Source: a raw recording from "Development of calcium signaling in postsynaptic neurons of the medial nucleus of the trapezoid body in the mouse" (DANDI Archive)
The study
The MNTB is an auditory brainstem relay of glycinergic neurons, each driven by a giant glutamatergic synapse, the calyx of Held. Calcium was imaged in brainstem slices from mice aged one day to three weeks (hearing onset is about day 12), during transmitter receptor agonists or trains of electrical stimuli, to ask how calcium signalling through these receptors changes with age.

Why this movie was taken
It is one of many recordings, not chosen for what it shows. A slice from a male mouse at postnatal day 7 receives NMDA, agonist of NMDA-type glutamate receptors; application time and dose are not stored. Widefield GCaMP fluorescence, brighter as calcium rises. Left: fluorescence, fixed contrast, not bleach-corrected. Right: dF/F against the first 40 s, smoothed and roughly bleach-corrected using the last 40 s (dark grey no change, black -4.7%, white +14.2%). Motion is not corrected: paired light and dark edges suggest movement, slowly darkening cells may be bleaching, and bands or uniform shifts may be optical. Every second raw frame, binned 4x4; 100 frames about 6 s apart, 0 to 594.9 s. Scale not recorded; the view may be rotated or mirrored.

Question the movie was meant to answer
Does calcium change in MNTB cells when NMDA is applied, and if so when, in which cells and for how long?

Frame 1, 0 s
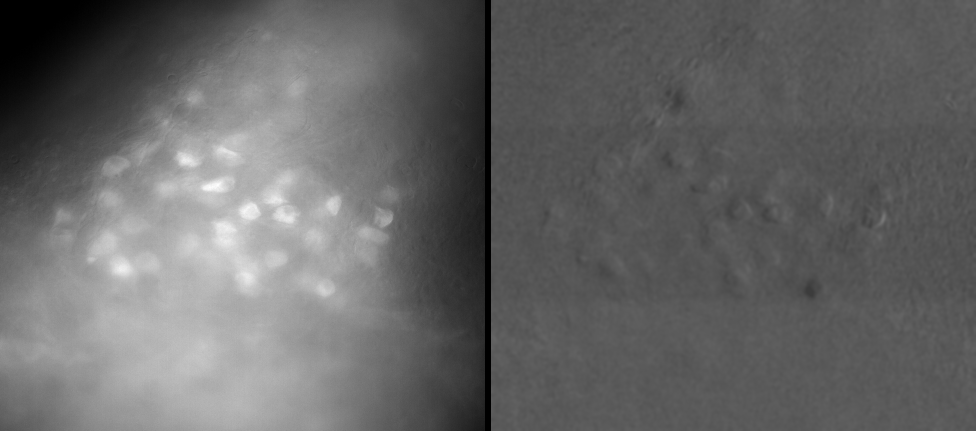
The MNTB principal neurons here are at rest or close to it, before any visible response to NMDA. About two to three dozen rounded somata glow in a cluster, blurred where they lie deeper in the slice. Their unequal brightness reflects GCaMP expression and depth as well as resting calcium, so it does not rank their activity.

In the intact brainstem, each glycinergic neuron is driven mainly by one calyx of Held, whose glutamate opens AMPA and NMDA receptors. At postnatal day 7, before hearing onset, other work shows calyces already formed and NMDA receptors not yet down-regulated (PMC7689866). Bath NMDA bypasses the calyx and tests the receptors directly. Calcium can enter through them, but magnesium block limits this at rest, so depolarisation, voltage-gated calcium channels and internal stores may shape the rise. Pumps, exchangers and mitochondria then restore baseline.

The dF/F is nearly flat across the nucleus, with no coordinated calcium rise. Paired light and dark edges on several somata suggest slight tissue movement. Two dark spots, one at the nucleus's outer edge beside dim tissue and one at the cluster's lower edge, are below their own 40 s average; those cells may become briefly active during baseline, though movement could also explain them.

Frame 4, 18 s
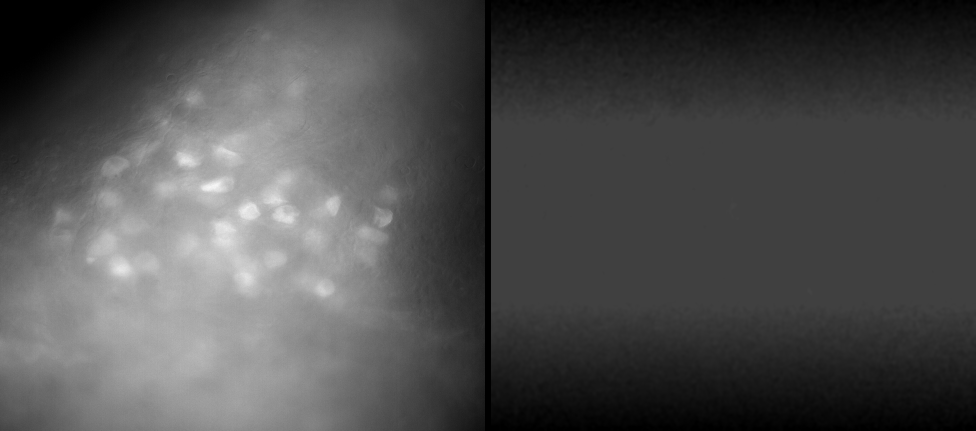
The MNTB neurons as a group stay at rest through 18 s, so there is no sign yet that NMDA has reached their receptors or that calcium entry has outpaced pumps and exchangers.

One cell is a possible exception. The soma at the cluster's lower edge, below its average at first, brightens by about a tenth relative to its surroundings by 12 s and holds that at 18 s. This could be a small spontaneous calcium rise, which immature auditory neurons can show, but one event in one cell is thin evidence. The dark spot at the nucleus's outer edge also fades over these seconds, but that soma does not brighten relative to its neighbours, so settling tissue explains it better. Paired edges on other somata fade in step.

The dark bands crossing the upper and lower tissue at 18 s are probably a brief illumination or readout change, since they ignore cell boundaries and reach into the dim surrounding tissue; they are not a fall in calcium. The featureless middle probably reflects this frame lying close to the baseline reference, so it is weak evidence that every cell is silent.

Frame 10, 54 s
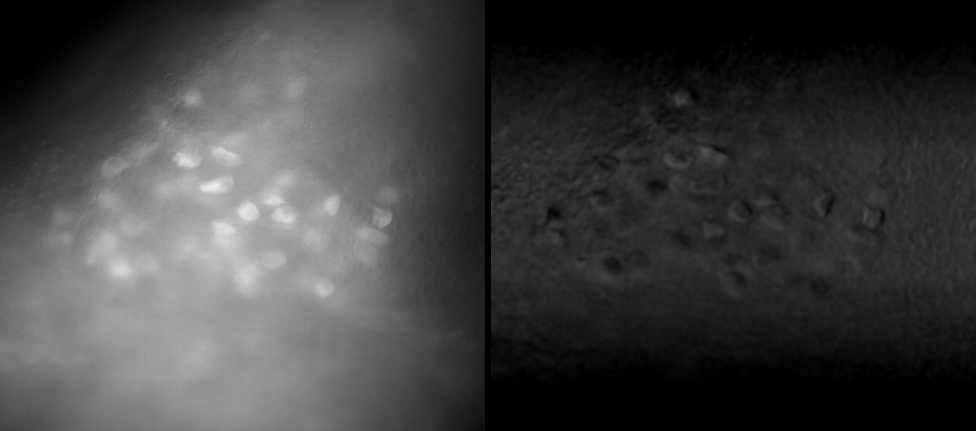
The MNTB neurons still show no coordinated calcium rise. The lower-edge soma falls back to its starting brightness by about 30 s, so its gain at 12 to 18 s was brief, as a small spontaneous calcium transient would be. It then darkens only slowly.

From about 30 s somata stand out progressively in the dF/F, as dark bodies or as paired light and dark edges, with the pattern strongest at 48 to 54 s. Neighbouring cells change in opposite directions and the texture at the nucleus's outer edge sharpens in step, so the slice is probably shifting sideways and slightly in focus; the tissue has moved by roughly a fifteenth of a soma width. Swelling or a change in bath flow could contribute, but neither can be confirmed here.

A few cells darken across the whole body, for which bleaching, defocus or a modest calcium fall could each be responsible. The outer-edge soma, dark at first, is now lighter than its surroundings and has gained steadily since about 36 s, as one central soma also appears to. A gradual gain in a few cells while neighbours fade fits refocusing better than calcium entry. NMDA may not have arrived, or magnesium block may still limit its effect.

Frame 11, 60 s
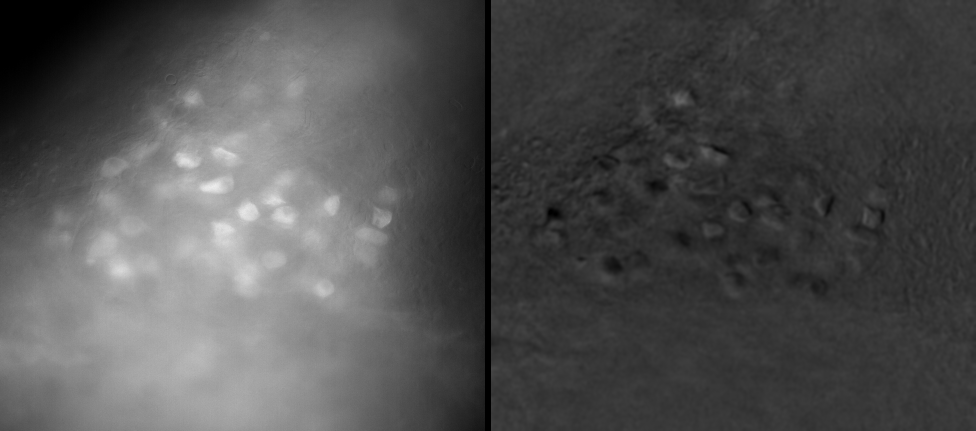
The MNTB neurons still show no coordinated calcium rise at 60 s. The broad recovery of dF/F in the tissue above and below the nucleus is not a response to NMDA: it spans cells, neuropil and the dim surrounding tissue alike within one 6 s step, so it is the optical banding lifting.

With that banding gone, the somatic pattern remains almost unchanged. The same cells stay darkened across their bodies, including the one at the cluster's lower edge, and others keep their paired light and dark edges. The pattern therefore belongs to the tissue, and it fits a slice that is still drifting slowly rather than jumping.

The outer-edge soma and the central soma also remain slightly lighter than their surroundings. A small sustained calcium elevation in these two is possible, but neither climbs in this step, and refocusing could produce the same offset. Either NMDA has not yet reached effective levels, or calcium entry remains too small for GCaMP to report.

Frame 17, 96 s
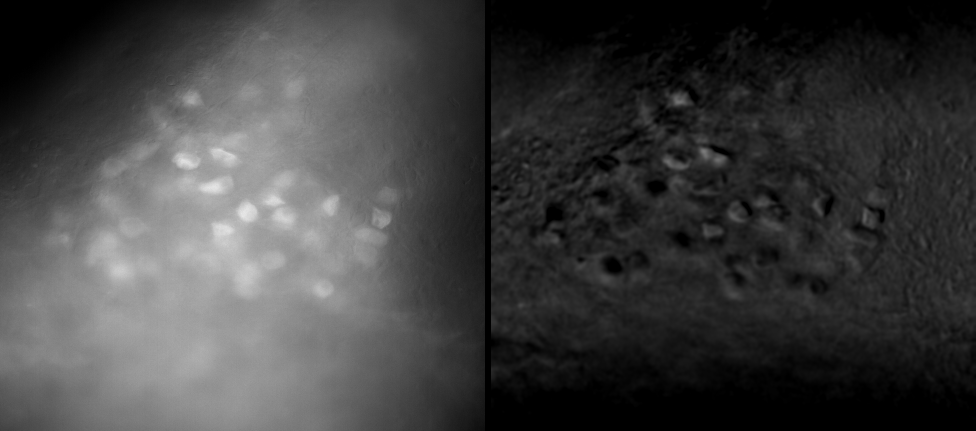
The MNTB neurons still show no coordinated calcium rise by 96 s; instead, several somata fall slowly further below their baseline. A few cells across the nucleus, especially toward its lower border, darken gradually and do not recover. A steady decline without a preceding peak is the wrong shape for calcium entry through NMDA receptors.

The outer-edge soma does the opposite, gaining roughly another tenth in brightness over its surroundings without any decay. Some cells fading while another brightens at the same slow pace is what a changing focal plane produces, and neither bleaching nor calcium alone would give both signs. Defocus is therefore the likeliest cause, with bleaching adding to it, though a slow fall in resting calcium cannot be excluded. Paired edges and the texture at the nucleus's outer edge strengthen over the same seconds, as expected while the tissue drifts.

The banding flickers on at 66, 78 and 96 s and largely lifts between, so it says nothing about calcium. Effective NMDA has probably not yet reached these cells.

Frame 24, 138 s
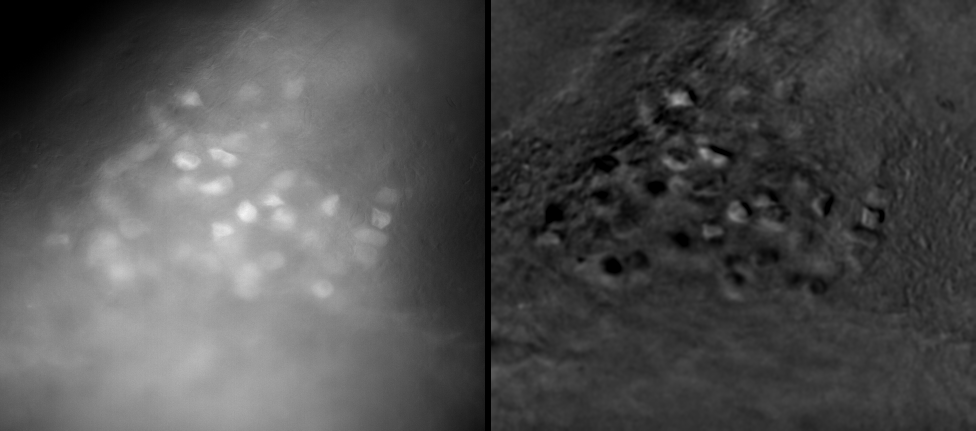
The MNTB neurons still show no coordinated calcium rise through 138 s, so NMDA has either not reached them at an effective level or is opening too little calcium entry for GCaMP to report.

The one abrupt change, at 120 s, is mechanical. The whole nucleus jumps by about a tenth of a soma width and returns by 126 s, so light and dark edges deepen together on somata and in cell-poor tissue, and a soma at the lower border turns nearly uniformly dark. A synchronous calcium change would not displace the cells or brighten one side of each. A bath disturbance could cause it, but does not show that drug arrived. A slight brightening at 132 s covers the dim surrounding tissue equally, so it is optical.

The slow opposite changes continue: the darkest lower and central somata lose about another seventh of their contrast between 96 and 138 s, while the outer-edge soma gains about a tenth. Refocusing remains the best explanation. The darkest cells sit near the display floor, where further bleaching or calcium decline would be hidden in dF/F.

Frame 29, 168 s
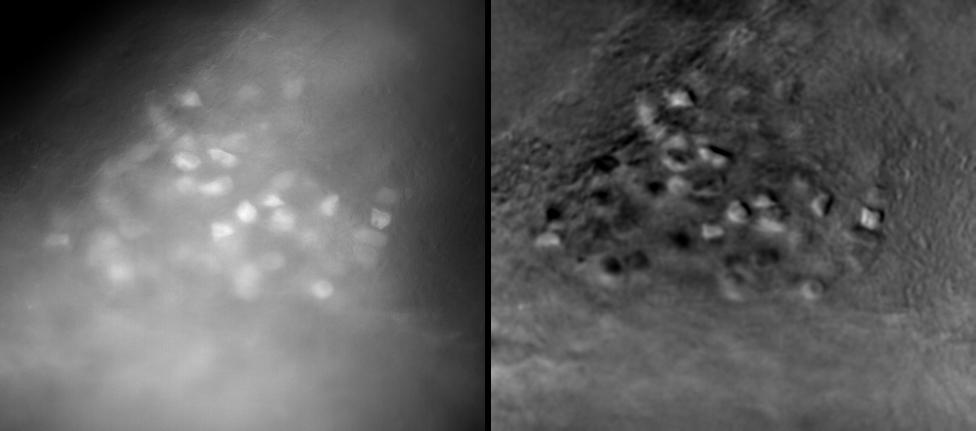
Calcium is probably beginning to rise, first in the tissue below the nucleus and at the nucleus's lower border. After little change to 150 s and a slight dip of the whole field at 156 s, the tissue below the nucleus climbs by nearly 3% by 168 s, against about 1.5% in the centre and well under 1% at the nucleus's upper end and beyond. A soma at the lower border goes from dark to lighter than its surroundings, gaining about a third in contrast within 12 to 18 s, and cells at both ends of the nucleus and along its outer edge brighten too. These gains build without matching dark edges, so displacement explains them poorly.

Calcium entry through NMDA receptors, perhaps helped by depolarisation that relieves magnesium block, would fit this onset. Its graded order suggests that drug is reaching the tissue from one side. An illumination change would raise all regions together, so the lead of the tissue below is probably calcium in deep cells or neuropil rather than an optical effect. The dim surroundings lighten a little as well, which scattered light could explain.

The response is uneven: some somata remain dark, perhaps because small rises are hidden beneath lost focus. No peak is visible yet.

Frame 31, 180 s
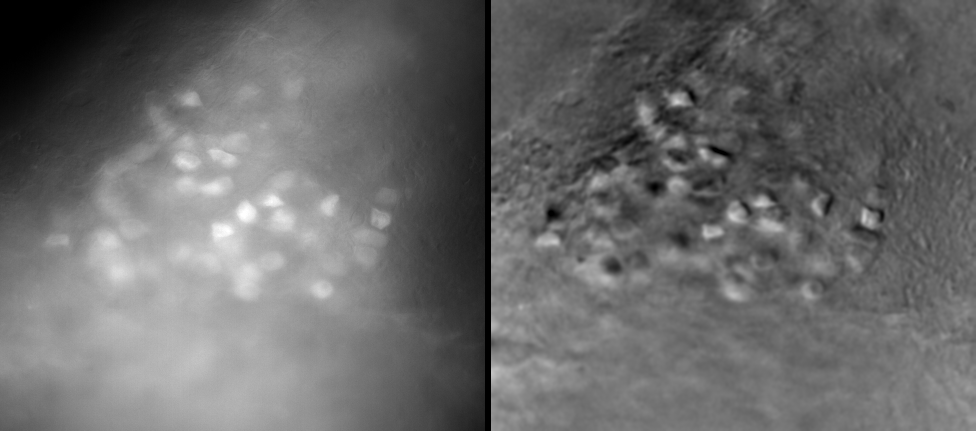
The MNTB neurons now show a coordinated calcium rise that is sweeping through the nucleus from its lower border. Between 168 and 180 s the dF/F climbs by about 3% in the lower nucleus and 2% in the centre, but only about 1% at the upper end. The tissue below, which led, gains little more and is reaching its own maximum of about 4%. Somata at the lower border and along the outer edge brighten in raw fluorescence as well. Edges on the sharply focused somata barely change, and regions this far out of step rule out a uniform optical shift.

The acceleration fits NMDA reaching effective levels, with depolarisation relieving magnesium block and probably recruiting voltage-gated calcium channels, so that entry outpaces clearance. The sweep could follow drug moving in with the bath flow; activity spreading through the circuit would be expected to travel much faster.

Responses differ between cells. Several bright, sharp somata gain a fifth or more in contrast, while others gain no more than the haze around them. Those may be damaged surface cells with already high calcium, may have few receptors, or may be losing focus. A few somata stay dark, and no peak is visible in the nucleus yet.

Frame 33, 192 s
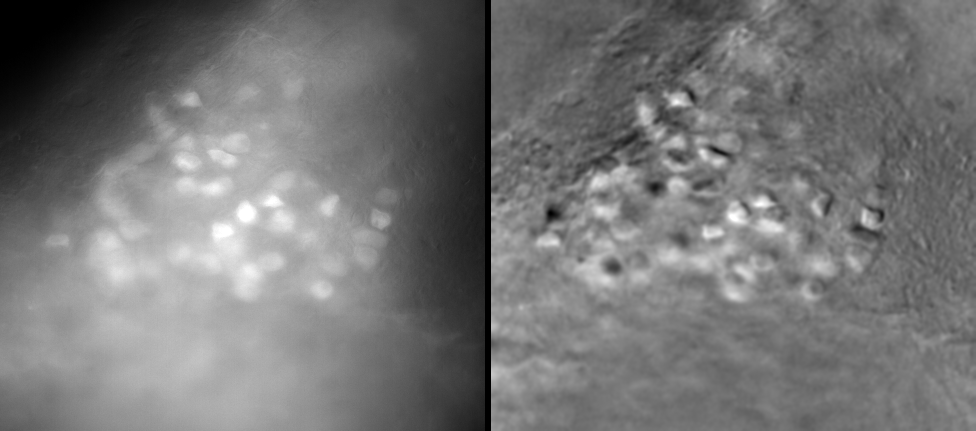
The calcium rise in the MNTB neurons is still growing and has moved further up the nucleus. Between 180 and 192 s the lower border and centre gain about another 3% and the upper end nearly catches up in pace, while the tissue below the nucleus is level at about 4%. Deep, blurred somata along the outer edge and lower border brighten further. Beside one sharply edged soma, a neighbour emerges as a whole light disc, as expected for calcium filling a cell body rather than a shifted edge.

The tissue between somata lightens too. This could be calcium in dendrites, but scattered light from deeper responding cells is at least as likely in widefield. The tissue above the nucleus also lightens, by about 2.5%, with no banding over it, so the rise is now reaching beyond the upper end as well. A uniform optical change would not raise one side and leave the other flat.

Calcium entry, probably through NMDA receptors and voltage-gated channels, therefore still exceeds clearance in the nucleus, while below it the two are near balance. One central dark soma is fading toward neutral, but others remain dark, and no peak is visible in the nucleus.

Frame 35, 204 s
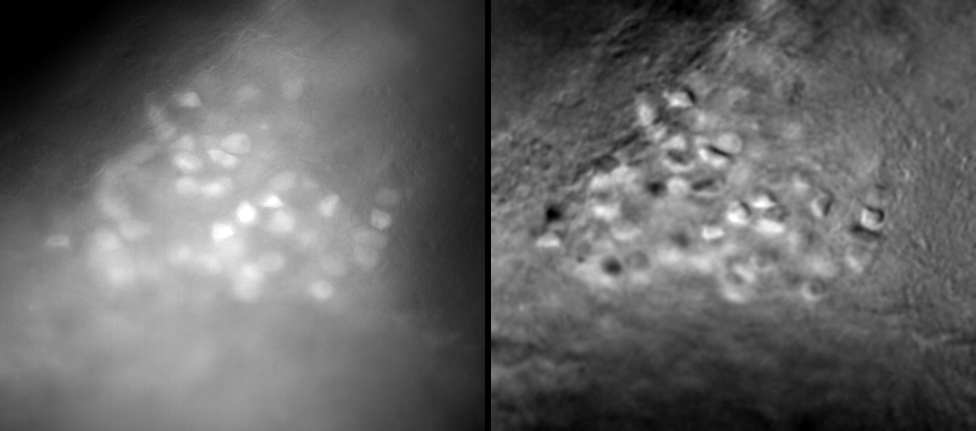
The MNTB neurons toward the lower border hold their calcium rise, while those in the centre and at the upper end are still climbing. By 198 s the lower nucleus has gained only a few tenths of a per cent more, the centre nearly 1%, and the upper end and the tissue above it more than 1%; the tissue below has begun to fall. The response is therefore levelling off in sequence, in the order in which it began. Where it is level, entry through NMDA receptors and any recruited voltage-gated channels is roughly matched by pumps, exchangers and mitochondrial uptake. Receptor desensitisation or calcium-dependent inactivation could also be limiting entry, but the movie cannot separate these.

The abrupt darkening above and below the nucleus at 204 s is the optical banding returning, not calcium clearance. It reaches the lower-border cells, so their slightly weaker signal there cannot be read as recovery, and it hides whether the tissue above is still rising. The dark somata stay dark, and edged somata barely change, arguing against new slice movement. Twelve seconds is too short to confirm a peak.

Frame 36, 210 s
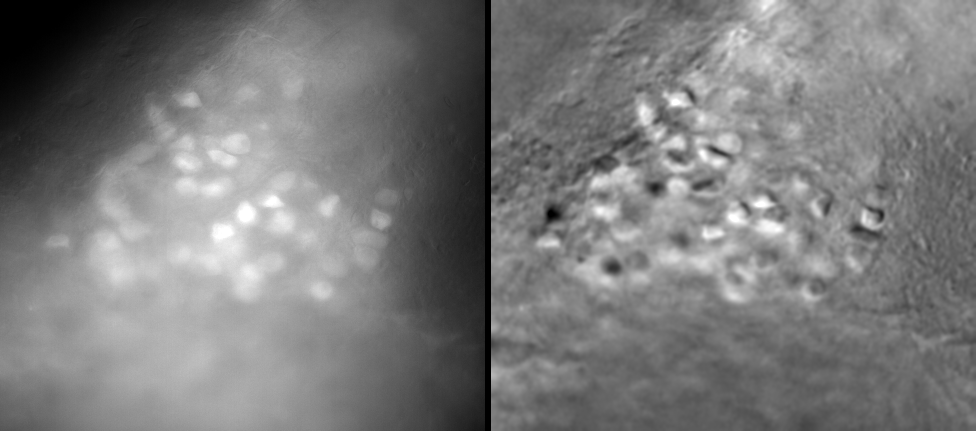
The MNTB neurons hold their calcium elevation at 210 s, with the lower nucleus level and the upper end still gaining. Responding somata at the outer edge, in the centre and along the lower border look almost the same one step later, so calcium entry and clearance there are probably near balance, with NMDA perhaps still present. About 18 s of level signal is too short to separate a sustained plateau from a broad peak.

The sudden lightening above and below the nucleus is mainly the optical banding lifting. It does not account for everything: compared with 198 s, the last step before the band, the tissue above the nucleus is about 2.4% brighter and the upper end about 1.7% brighter, while the tissue below is about 0.5% dimmer. The calcium rise is therefore still arriving on the upper side as it recedes on the lower side.

The lower-border somata stay lighter than their surroundings with the banding gone, so their response has not obviously begun to recover. The dark somata remain dark and the paired edges are unchanged, so there is no sign of fresh slice movement.

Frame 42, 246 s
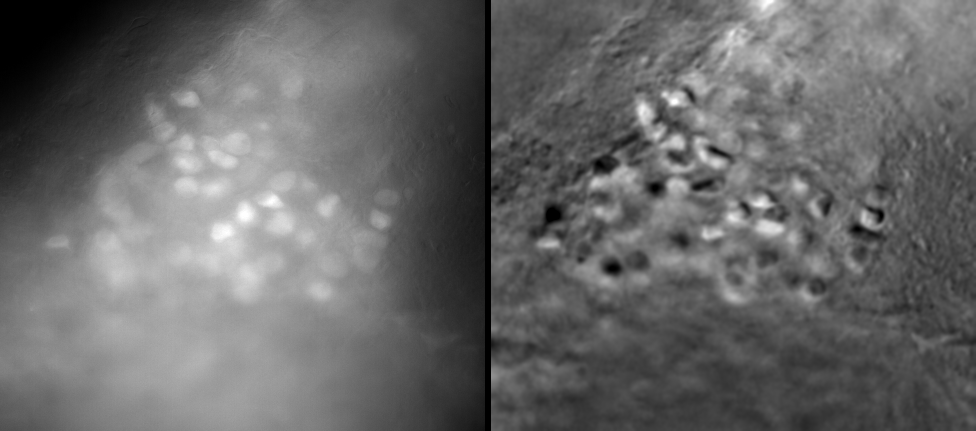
The MNTB neurons are starting to clear their calcium load, and they do so in the order in which they responded. The lower nucleus and centre fade from about 216 to 222 s, whereas the upper end and the tissue above it crest only at about 216 to 222 s and hold most of that to 240 s. The tissue below the nucleus, first to rise, has lost about half its gain by 240 s. Deep, blurred somata at the outer edge and lower border lose brightness in both dF/F and raw fluorescence. Each part of the nucleus thus shows a broad peak rather than a long plateau. Entry has fallen below extrusion and uptake; NMDA washing out, receptor desensitisation or calcium-dependent inactivation could each explain this.

Recovery is partial and uneven. Several central and edge somata stay light, while the left-hand cells of the lower border darken further, consistent with a small rise fading over earlier loss of focus. The sharper drop at 246 s, a little over 1%, also crosses the dim surrounding tissue, so most of that step is optical. The paired edges hardly move, making a sudden slice shift unlikely.

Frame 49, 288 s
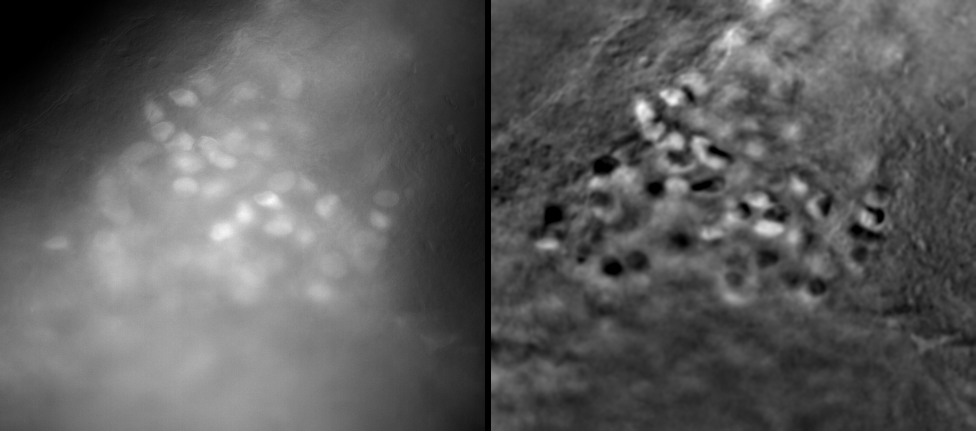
The MNTB neurons continue to clear calcium, slowly and without a second rise, and the upper end is last. From 246 to 288 s the dF/F in the centre falls from about 3.6% to 1.8%, while the upper end still stands near 3% and the tissue below the nucleus has already slipped under its baseline. Deep, blurred somata along the outer edge and lower border fade in raw fluorescence too, and the haze between cells thins, as expected if deeper responders contributed scattered light. Such a gradual fall probably reflects NMDA leaving the tissue or receptors losing activity as well as calcium extrusion, since clearance alone is often faster.

Several somata along the lower border and near the outer edge now sit below their own baseline, and the darkest deepen further. Recovery alone would stop at baseline. The nucleus is meanwhile sliding slowly and changing focus, and these spots lie mostly where bright cells began, so cells leaving the focal plane or their starting place probably explain them, with bleaching adding to it. The light central and edge somata barely change, so their offsets, partly present before the response, are not good evidence of sustained calcium.

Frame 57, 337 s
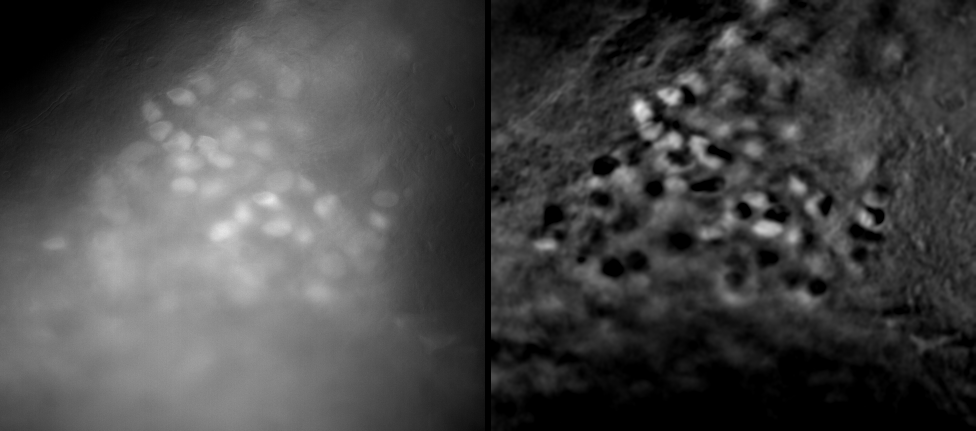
The MNTB neurons are completing their recovery, with no second calcium rise through 337 s. The broad signal keeps falling: the centre loses nearly 2% of dF/F and returns to its baseline by about 330 s, and the upper end, which peaked last, still stands about 1.5% above. Haze among the deeper cells thins with it, so residual calcium clearance is probably still under way there.

A few whole somata, including a central one, another near the outer edge and some along the lower border, sink further below baseline between 288 and 330 s. The nucleus slides by more than a further twentieth of a soma width over this interval and its focus keeps changing, so these cells more likely reflect displacement and defocus, with some bleaching, than low calcium. A true fall below resting calcium remains possible.

The light edge and central somata hardly change, so renewed calcium entry is not evident. The abrupt darkening above and below the nucleus at 294 s lifts by 300 s and returns at 337 s, as the optical banding did before, so the lower tissue has not suddenly lost calcium.

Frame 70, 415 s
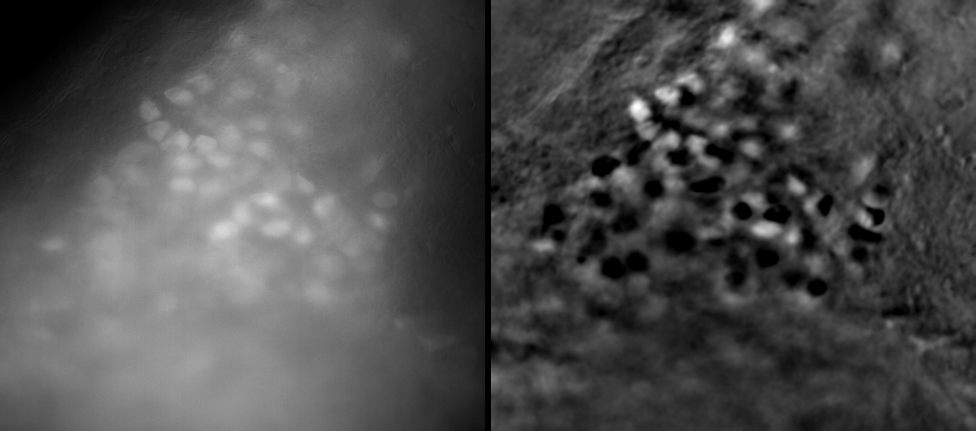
The MNTB neurons are past their response to NMDA and show no second calcium rise through 415 s. The last of the broad elevation drains from the upper end, which nears its baseline by about 360 to 415 s, so the whole response has lasted three to four minutes there.

Individual somata keep declining: cells near the outer edge, in the centre and along the lower border deepen or widen below baseline without any preceding peak. They look darkest at 391 s partly because the whole field, dim surroundings included, dips briefly then. The light central soma and the isolated light soma outside the main cluster both fade somewhat by 415 s, while one at the outer edge brightens slightly. Edge somata also look sharper, the nucleus continues to slide, and new cells come into view as others blur, so slow refocusing explains these opposite changes better than separate calcium signals. Bleaching may add to the decline.

The tissue below the nucleus recovers by 355 s, darkens at 403 s and recovers again, following the optical banding rather than calcium.

